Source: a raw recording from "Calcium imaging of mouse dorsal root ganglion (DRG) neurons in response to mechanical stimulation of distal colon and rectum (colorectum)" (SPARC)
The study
The authors image dorsal root ganglia (DRGs, T12 to S1) still connected to the mouse colorectum ex vivo, stimulate the colorectum mechanically and then chemically, and map which sensory neurons respond and in which ganglia.

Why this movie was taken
It is one of many recordings made to survey colorectal afferents, not chosen for its content. It shows the T13 DRG of a female, 15.5 weeks, saline group. VGLUT2 neurons express GCaMP6f (brighter when calcium rises); only a small share of a ganglion's neurons serve the colon. The stimulus, read from the file name, is mucosal shear (fluid flow along the colorectal lining); its onset is not recorded. Widefield. Top: fluorescence, reduced in size. Bottom: same field aligned, each spot's rise over baseline relative to its surroundings (black none, white 4%), lightly smoothed; it hides field-wide changes, and movement, focus shifts or debris can light it up. 175 frames, listed as 0 to 34.8 s, one kept in 12 of 2100, so brief events may be missed. The record's frame rate and pixel size do not fit this file; scale unknown.

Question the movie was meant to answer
Do any neurons in this ganglion change calcium during mucosal shear, and if so where and when?

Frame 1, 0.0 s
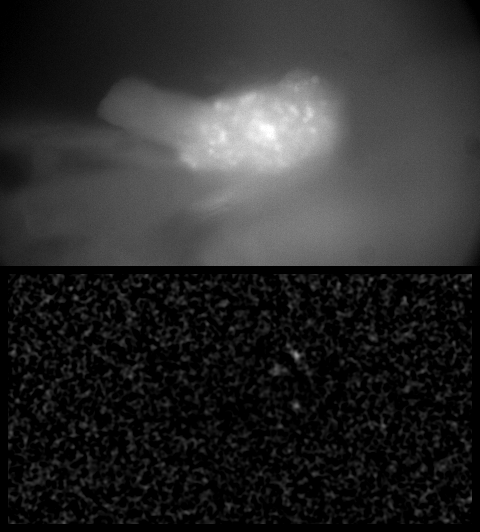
The T13 dorsal root ganglion holds the cell bodies of sensory neurons, each of which sends one axon branch to a peripheral target and another to the spinal cord. Here the VGLUT2 neurons, which include most nociceptors, carry GCaMP6f, and their somata appear as bright grains packed into the ganglion, blurred together by widefield light from deeper cells. The dimmer, smooth trunk leaving one end is probably a root or nerve, since it carries axons without somata.

Fluid shear along the colorectal lining should deform mucosal afferent endings and open mechanically gated channels. If enough current flows, spikes travel to the ganglion, invade the soma and open voltage-gated calcium channels, so GCaMP6f brightens within a fraction of a second and fades more slowly as calcium is cleared. Only the few colon-projecting neurons are expected to respond.

At this moment most of the ganglion is at rest. Bright somata need not be active, because resting brightness also depends on sensor expression and depth. The rise map shows three weak spots within the ganglion, in the half away from the trunk. They could be slightly raised calcium in a few neurons, or a small shift of bright cells relative to the baseline; a single frame cannot tell which.

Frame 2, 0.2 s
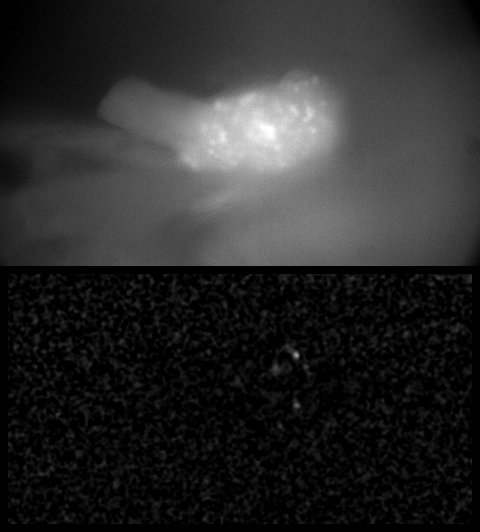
The ganglion stays essentially at rest over this interval, with no new neuron raising its calcium. The same three weak spots persist in the half away from the trunk, so they are unlikely to be random noise. The spot nearest the ganglion's upper edge looks a little crisper, but the background flicker has dropped across the whole field, including where there are no neurons, so this need not mean more calcium.

Persistence for 0.2 s does not settle the cause. GCaMP6f typically takes a few tenths of a second or longer to fade after a burst of spikes, so a few neurons that were already active could look like this. A shift of the whole ganglion is a poor explanation, because its cells lie within a few percent of a soma width of their usual place, too little to brighten the upper spot by about 3%. The faint rim beside that spot, on the side of the ganglion's edge, weakens in 0.2 s and may be a second soma fading. Nothing here can yet be tied to shear.

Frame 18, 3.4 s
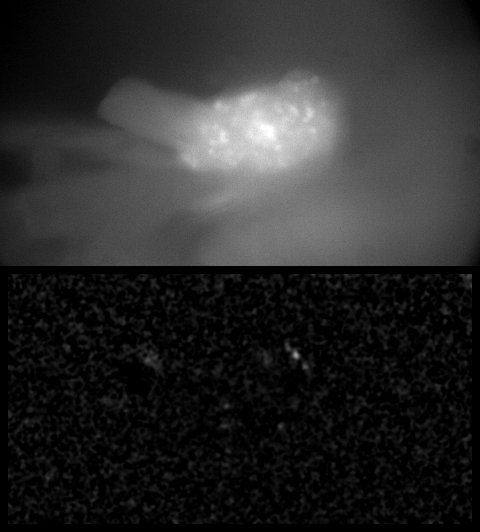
Several single neurons are already signalling, each on its own schedule. At the ganglion's upper edge, just beside the original upper spot, one soma brightens sharply at about 1.4 s and again at 3.0 s. Each rise is about 3% within 0.2 s and halves in roughly half a second, as expected when a few spikes let calcium in and GCaMP6f releases it. Only that soma brightens, with no dark patch beside it to suggest that a bright cell has shifted.

The original upper spot is a separate neuron, and it stays raised throughout. Together with a weaker site on its other side they make the slanting row seen at 3.4 s. A neuron near the lower margin also jumps by 2.4 to 2.6 s and is about half faded by 3.4 s, which fits one brief burst. A fourth, among the bright somata on the trunk side, appears by 1.6 s and stays weakly raised.

The trunk's diffuse rise and dark partner come and go, but the somata do not follow them, so local movement there does not explain the cells. Most neurons stay quiet, and nothing yet marks shear onset.

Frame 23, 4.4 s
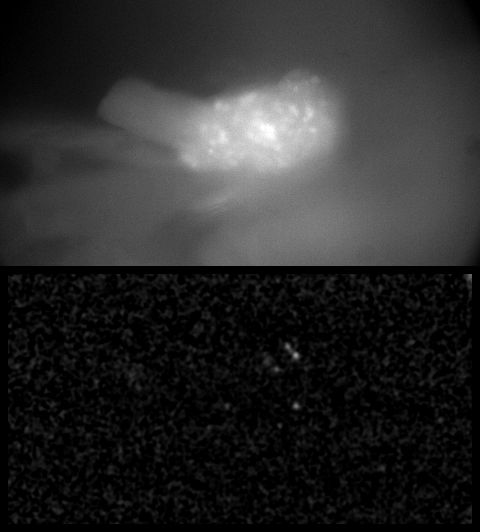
One neuron in the lower half of the ganglion, away from the trunk, probably fires just before 4.2 s. Its compact rise is absent at 4.0 s, clear at 4.2 s and slightly stronger at 4.4 s, a jump of more than 2%. Spikes invading the soma would let calcium in this quickly, and GCaMP6f would then hold the signal for a while. It lies at the lowest of the spots present at the start, so the same cell may have been active then.

A second neuron, below the upper row, fires at nearly the same time: its soma-sized rise builds from 3.6 s, peaks at 4.0 s and weakens by 4.4 s. It is blurrier, so it may lie deeper, and it matches the third spot seen at the start.

The row changes because its members act separately. The pulsing neuron at the upper edge falls silent by 3.8 s and starts another burst by 4.4 s, while the site at the other end fades and the middle neuron stays raised.

Most neurons stay quiet. A few cells cannot show whether shear has begun, since sensory neurons can also fire spontaneously.

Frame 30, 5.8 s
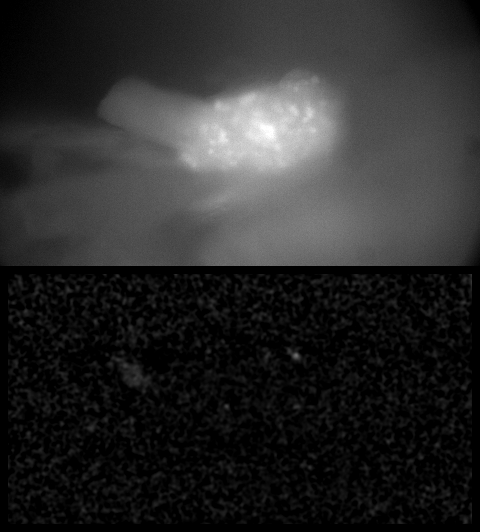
The neuron in the lower half of the ganglion, away from the trunk, now recovers. Its rise holds until about 5.0 s and falls to about half by 5.6 s, without shifting position, and is faint at 5.8 s. The abrupt start and slower fade fit a short burst of spikes, after which pumps and buffers clear calcium and GCaMP6f releases it.

The pulsing neuron at the upper edge peaks at 4.6 s, its third clear burst, and is back at background by 5.6 s. The bursts are about 1.6 s apart. Its neighbour in the row fades only slowly, so they do not share one cause. The blurrier neuron below the row also recovers by 5.8 s. The trunk-side neuron stays weakly raised.

The trunk's diffuse rise strengthens by 5.8 s beside a darkened area. Its somata-free location and paired darkening suggest local movement more than axonal calcium, while the ganglion itself barely moves.

Three neurons have now fired and recovered independently. That is ongoing activity in single cells, and without a shared start nothing yet marks a response to shear.

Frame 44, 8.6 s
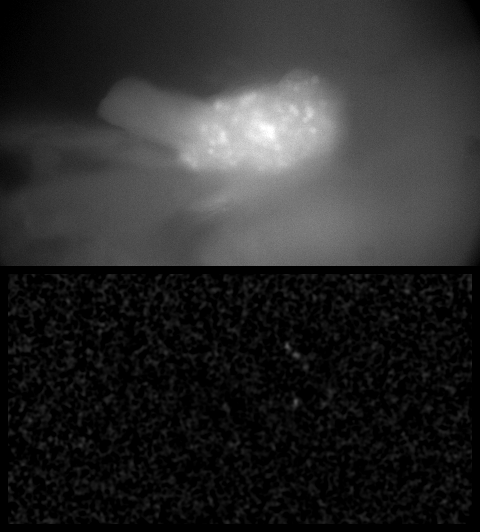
The lower half of the ganglion, away from the trunk, becomes active again, but probably in a different neuron. A compact rise builds from about 6.4 s, peaks at 7.6 and 8.4 s and lies slightly nearer the upper edge than the soma that fired at 4.2 s. A neighbouring cell firing two bursts would explain this; another part of one large soma is not excluded.

The pulsing neuron at the upper edge bursts again, peaking at 6.4 and 8.4 s and falling to background at about 8.0 s. The middle member of the row keeps fading slowly, which is why the row seems to lengthen and shorten. The trunk's rise at 5.8 and 7.4 s happens to fall in the gaps between these bursts, but their intervals differ and the ganglion hardly moves.

The trunk-side neuron remains raised until about 7.4 s and then sags to a low near 8.0 s. A faint, diffuse rise at the ganglion's far end could be edge movement or a deep cell. The activity stays unsynchronised, so shear onset remains unmarked.

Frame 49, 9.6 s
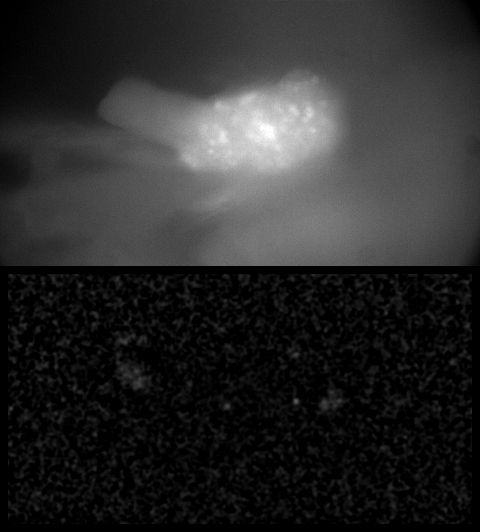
The recently active neuron in the lower half of the ganglion probably fires a third time. Its signal fades by 9.0 to 9.2 s and returns at 9.6 s as a compact rise in the same place. The trunk-side neuron also recovers from its sag, climbing from 8.8 s and becoming distinct by 9.2 s. It has been weakly raised for most of the time since about 1.4 s, so this is renewed activity. Repeated spikes could explain both.

The pulsing neuron at the upper edge fades from its 8.4 s burst and is quiet by 9.6 s, while the next site in the row rises briefly near 8.8 s.

A rise at the ganglion's far end is compact at 9.0 s but spreads by 9.2 to 9.4 s beyond what one sharply focused soma would give. A deep neuron or local change of focus could do this. The trunk's diffuse rise also returns beside a darkened area, which suggests movement there. The ganglion stays within a few percent of a soma width of its place, so that movement does not account for the compact rises. Nothing marks shear onset.

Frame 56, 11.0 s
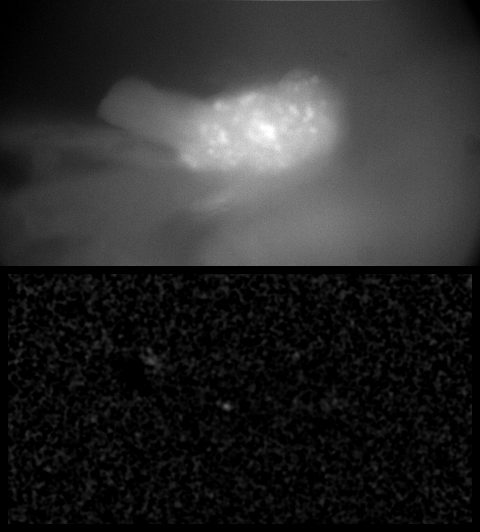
The neuron among the bright somata on the trunk side strengthens to its highest level so far, a rise of about 2% since its low near 8 s. It holds its place throughout. Continued or repeated firing could do this by letting calcium in faster than pumps clear it, although a slow, local focus change is not excluded.

The pulsing neuron at the upper edge fires again, peaking at 10.2 s and fading by 10.8 s. The recently active neuron in the lower half peaks at 9.8 s and fades in place by 10.6 s, as expected after a third short burst.

The trunk behaves differently from any of these cells. Its diffuse rise fades by 10.6 s, then at 11.0 s a rise appears on the opposite side, with darkening where it had been. Local tissue movement would reverse the pattern this way; axonal calcium would not. The trunk-side neuron stays raised through the reversal, so the two are separate.

One sustained and two intermittent cells are compatible with a shear response, but without a known onset they could be spontaneous.

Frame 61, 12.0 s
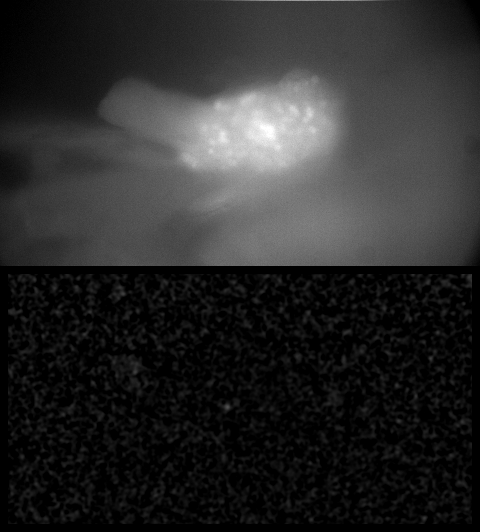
The trunk-side neuron probably starts to recover. Its compact rise holds through about 11.6 s, then weakens in place and is still clear at 12.0 s. A slowing of firing, with calcium cleared faster than it enters, would explain this gradual fade. The signal outlasts the trunk's reversal and its return, and the ganglion barely moves, so tissue movement explains it poorly, although a slow focus change is not excluded.

The pulsing neuron at the upper edge fires again. Its soma brightens from 11.2 s, peaks at 11.4 to 11.6 s and is almost back to background by 12.0 s. This is the same quick rise and half-second fade as in its earlier bursts, and the gap since the last peak, about 1.2 s, shows that its rhythm is irregular.

The trunk's original diffuse rise has now returned roughly every two seconds since 5.8 s, perhaps driven by pulsing perfusion. The neuron's bursts keep no fixed place in that cycle. No other neuron clearly joins in, and nothing marks shear onset.

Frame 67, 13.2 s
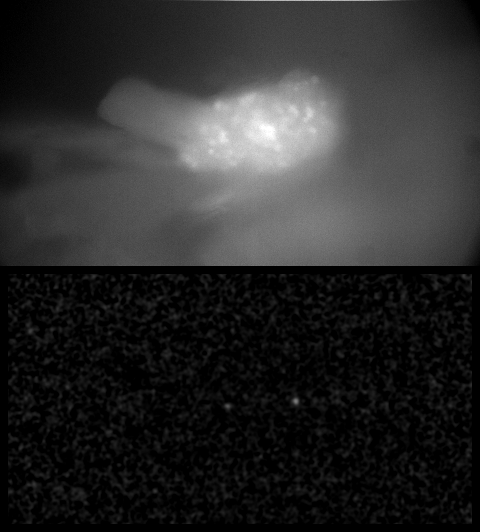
One neuron in the lower half of the ganglion, away from the trunk, fires more strongly than before. A compact rise, in the place that brightened at 7.6 to 9.8 s, is distinct by 12.4 s and strengthens through 13.2 s to nearly 3%. Repeated spikes could do this, with each adding calcium before the last has cleared. Only the soma brightens, without a dark partner, so a shift is unlikely.

The pulsing neuron at the upper edge bursts at the same time, peaking at 12.6 s and falling by 13.2 s. The trunk-side neuron, which had begun to recover, regains some signal by 12.8 s and then weakens.

The trunk's diffuse rise is present until 12.4 s, and blurrier rises appear between the lower neuron and the far end. The trunk signal is lost by 12.6 s and the others fade by 13.2 s while the lower neuron keeps brightening, so they have different causes.

Three neurons are now active together, but the pulsing cell was already firing and the trunk-side cell was already raised. Nothing marks shear onset.

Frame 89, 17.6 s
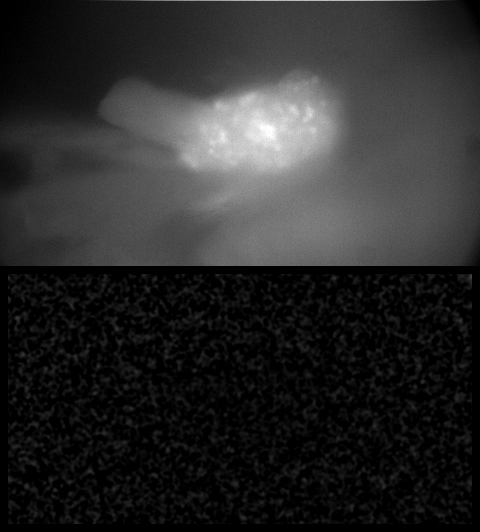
The lower and trunk-side neurons recover over this interval, while the one at the upper edge keeps pulsing. The lower neuron holds until 13.4 s, falls to half by 13.8 s and is nearly back to background by 14.4 s. It stays in place as it fades, which fits spikes stopping and pumps clearing the calcium.

The trunk-side neuron fades more slowly. It keeps its place through 15.4 s, is faint at 16.2 s and is then lost. It outlasts both the trunk's diffuse rise at 14.6 s and the reversed pattern at 15.4 s, so a slow decline in spike activity is plausible, as is a slow focus change.

The upper-edge neuron bursts with peaks at 14.0, 15.6 and 16.4 s. The pause near 15 s and the longer one by 17.6 s are gaps in its irregular firing, which need no movement of the trunk to explain them. Its neighbour in the row, raised since the start, has now declined almost to background.

At 17.6 s no neuron is above the local background. This shows no sustained shear response, but cannot show whether shear is on.

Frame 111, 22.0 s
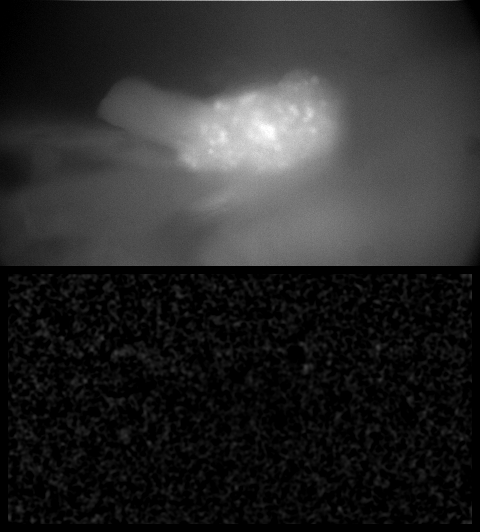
The neuron at the ganglion's upper edge starts pulsing again, with peaks near 18.0, 18.6 and 19.8 s. These come so close together that calcium does not fully clear between them, which makes the signal look continuous, and they are among the cell's strongest. By 20.8 s it has fallen silent. It had fired every 0.6 to 2 s since the start, so this is the first long pause.

Two other single cells rise briefly. The blurrier neuron below the row, last clearly active at 4.0 s, brightens at 18.0 to 18.4 s. At 21.0 s a neuron lower in the row brightens by about 2% in the same place as its weaker rises at 3.4 and 8.8 s, and it fades by 22.0 s. The trunk's rise is present then, but the ganglion does not shift enough to explain it.

The soma-sized dark patch at 22.0 s is the row's middle neuron, now below its baseline after a long decline. Slow calcium clearance or sensor bleaching could do that.

The lower neuron stays quiet and the trunk-side neuron flickers only weakly. No group of neurons joins in, so shear onset is still unmarked.

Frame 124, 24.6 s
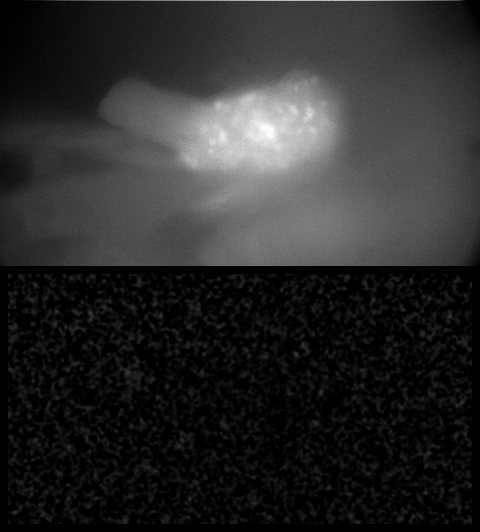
The ganglion is nearly at rest, with the lower, trunk-side and pulsing upper-edge neurons all quiet. The pulsing neuron has now been silent for almost 4 s, the longest gap so far.

One neuron may still signal weakly. The middle member of the upper row, dark at 22.0 s, brightens by 1.5 to 2% at 22.4 s, fades by 23.2 s and rises again at 24.2 s. A few spikes at each step could do this, now that its long decline has ended. The ganglion stays still to within a few percent of a soma width, so a shift of this bright soma is a weaker explanation.

Tissue movement probably explains the trunk. Its rise lies along its upper side at 22.0 s, reverses to where it had been dark by 22.4 s, is gone by 22.8 s, and faintly returns in the reversed position at 24.6 s. That spacing of about 2 s fits the earlier rhythm, and the side-to-side switch argues against axonal calcium.

Colon neurons may be absent here, silent or firing too little to detect, so the quiet does not show whether shear is on.

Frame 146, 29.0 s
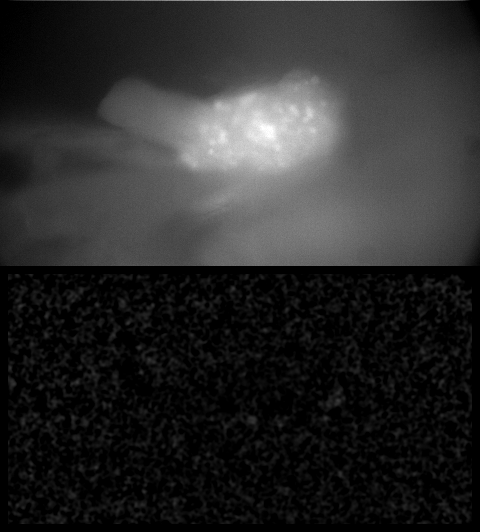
Most neurons in the ganglion stay at rest, but three known cells become active again in turn. All are quiet at 25.4 to 26.0 s. The blurrier neuron below the upper row then brightens at 26.6 s, peaks by 27.0 s and is back at background by about 27.8 s, in the same place as its rises at 4.0 and 18.2 s. A brief burst followed by calcium clearance would explain this.

The neuron near the lower margin, which fired at 2.6 s, jumps by about 2% at 27.4 s, holds until 28.2 s and weakens by 29.0 s without quite being lost. The pulsing neuron at the upper edge makes a small rise at 28.0 s, its first after some 8 s of near silence.

A faint spot nearer the trunk at 28.8 to 29.0 s accompanies a diffuse rise at the far end and renewed darkening on the trunk, and is too weak to assign.

The return of the same cells, each with its own timing, looks like intermittent ongoing firing. Their rises overlap only partly and start separately, so nothing marks a shear response.

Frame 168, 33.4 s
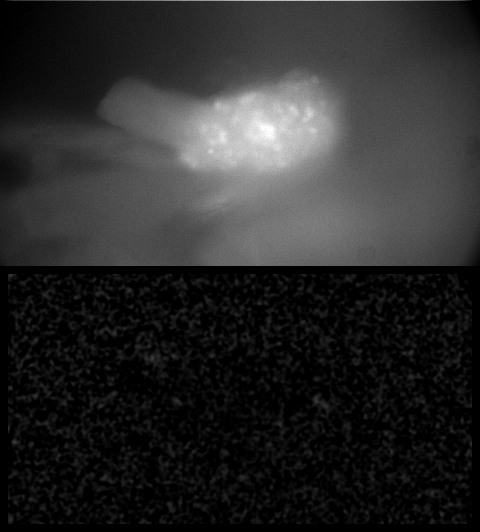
The blurrier neuron below the upper row fires another brief burst. Its compact, soma-sized rise is barely present at 29.8 s, peaks at 30.2 to 30.4 s, weakens in place by 31.2 s and is almost gone by 32.0 s. Calcium entering quickly with spikes and then being cleared would give this sharp start and slower fade. It lies where the spot at 26.8 s did, and where rises appeared at 4.0 and 18.2 s, so this is probably one intermittently active cell. The pulsing neuron at the upper edge adds one small burst at 31.4 s, far less often than before.

The ganglion now makes its only clear sideways shift, by a few percent of a soma width at about 31.8 to 32.2 s. It comes after the burst has faded and lights up no group of bright somata, which shows how little such a shift contributes to the compact rises.

The far-end and trunk rises return together at 33.2 to 33.4 s, with darkening beside the trunk's rise, so movement or focus probably drives both. Two brief bursts do not establish a shear response.

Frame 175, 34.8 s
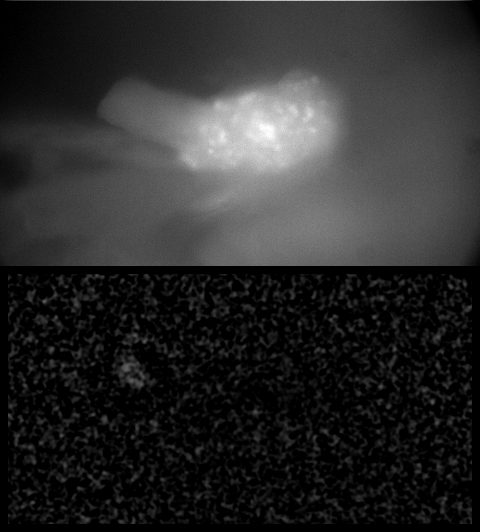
Two neurons fire briefly as the recording ends. Near the upper edge, about midway along the ganglion, a soma-sized rise of 1 to 2% appears at 34.2 s, peaks at 34.4 s and weakens in place by 34.8 s. The pulsing neuron at the outer upper edge bursts at the same moment, peaking at 34.2 s and fading by 34.8 s. A few spikes in each, followed by calcium clearance, would fit. The ganglion's shift had finished about 2 s earlier, so it does not explain the timing.

The trunk's upper-side rise and the far-end rise fade by 33.8 s, and the trunk then lights up on its other side, weakly at 34.4 s and strongly at 34.8 s. This suggests local movement. Flicker also grows across the field at 34.8 s, so that strength may be exaggerated.

Overall, a few single neurons fired. The clearest pulsed at the upper edge every 0.6 to 2 s from the start to about 20 s and only rarely afterwards. Some bursts overlapped, but no group of neurons started together, and with shear onset unknown a response is neither shown nor excluded.

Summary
DRG neurons relay colorectal stimuli to the spinal cord. If spikes invade a soma, calcium enters, GCaMP6f brightens, and the signal fades as calcium is cleared. Most VGLUT2 neurons here stayed near baseline, but a few changed calcium one by one.

The clearest lies at the ganglion's upper edge. It gave 14 bursts from 1.4 to 19.8 s, 0.6 to 2 s apart, each rising about 3% within 0.2 s and halving in about half a second. It then nearly stopped, with small bursts at 28.0, 31.4 and 34.2 s. Its neighbour, raised at 0 s, declined over about 15 s and rose weakly at 22.4 and 24.2 s. A blurrier neuron below them rose at 4.0, 18.2, 27.0 and 30.2 s. In the lower half one site rose at 4.2 s, and another, probably a neighbouring cell, at 7.6, 8.4, 9.8 and 13.2 s. A lower-margin neuron rose at 2.6 and 27.4 s. A trunk-side neuron was raised from about 1.4 s, sagged near 8 s, peaked near 10.8 s and was lost by about 17.8 s.

The trunk brightened on one side and darkened on the other, probably from local movement. The ganglion itself hardly moved until a small shift at about 32 s.

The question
Yes, single neurons changed calcium, but the movie cannot tie them to shear. The upper-edge neuron is the strongest case: only its soma brightened, and its bursts followed neither the ganglion's position nor the trunk's pattern. The trunk-side neuron is weaker, because its slow change could include focus drift.

Two comparisons argue against shear as the sole cause. The upper-edge site and the blurrier site also pulsed repeatedly in a recording of this ganglion labelled as distension, and in another shear recording. That other shear recording also contains abrupt, lasting rises of several percent in single cells, which this movie lacks. In other work, colorectal mucosal afferents are generally silent at rest and fire a brief burst when the mucosa is stroked (PMC6288476), so frequent pulsing from the first seconds looks more like ongoing activity. Onset is unknown, shear may already have been on, the map hides ganglion-wide changes, and brief events may be missed, so a response is not excluded.

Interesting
1. The upper-edge neuron pulsed for 20 s and then almost stopped. Its firing might be intrinsic, or driven by shear that ended or to which its ending adapted. Confidence that it fired is high; confidence in any link to shear is low. Full-rate traces, timed on-off shear, and blocking the nerve between colon and ganglion would separate these.

2. The trunk-side neuron changed over seconds, whereas the upper-edge neuron pulsed. They could differ in firing pattern (sustained versus bursting) or in calcium clearance. Confidence is low to moderate, because focus drift can mimic a slow change. A calcium-insensitive marker in the same somata would test this, and colon retrograde labelling would show whether either cell serves the colon.

3. The trunk's pattern returned about every 2 to 2.5 s for part of the movie. Perfusion pulses or movement of attached tissue could tug the nerve. Confidence is moderate for movement; the neurons' bursts did not keep step with it, so there is no sign that it excites them. Recording pump phase and stopping the flow would test this.

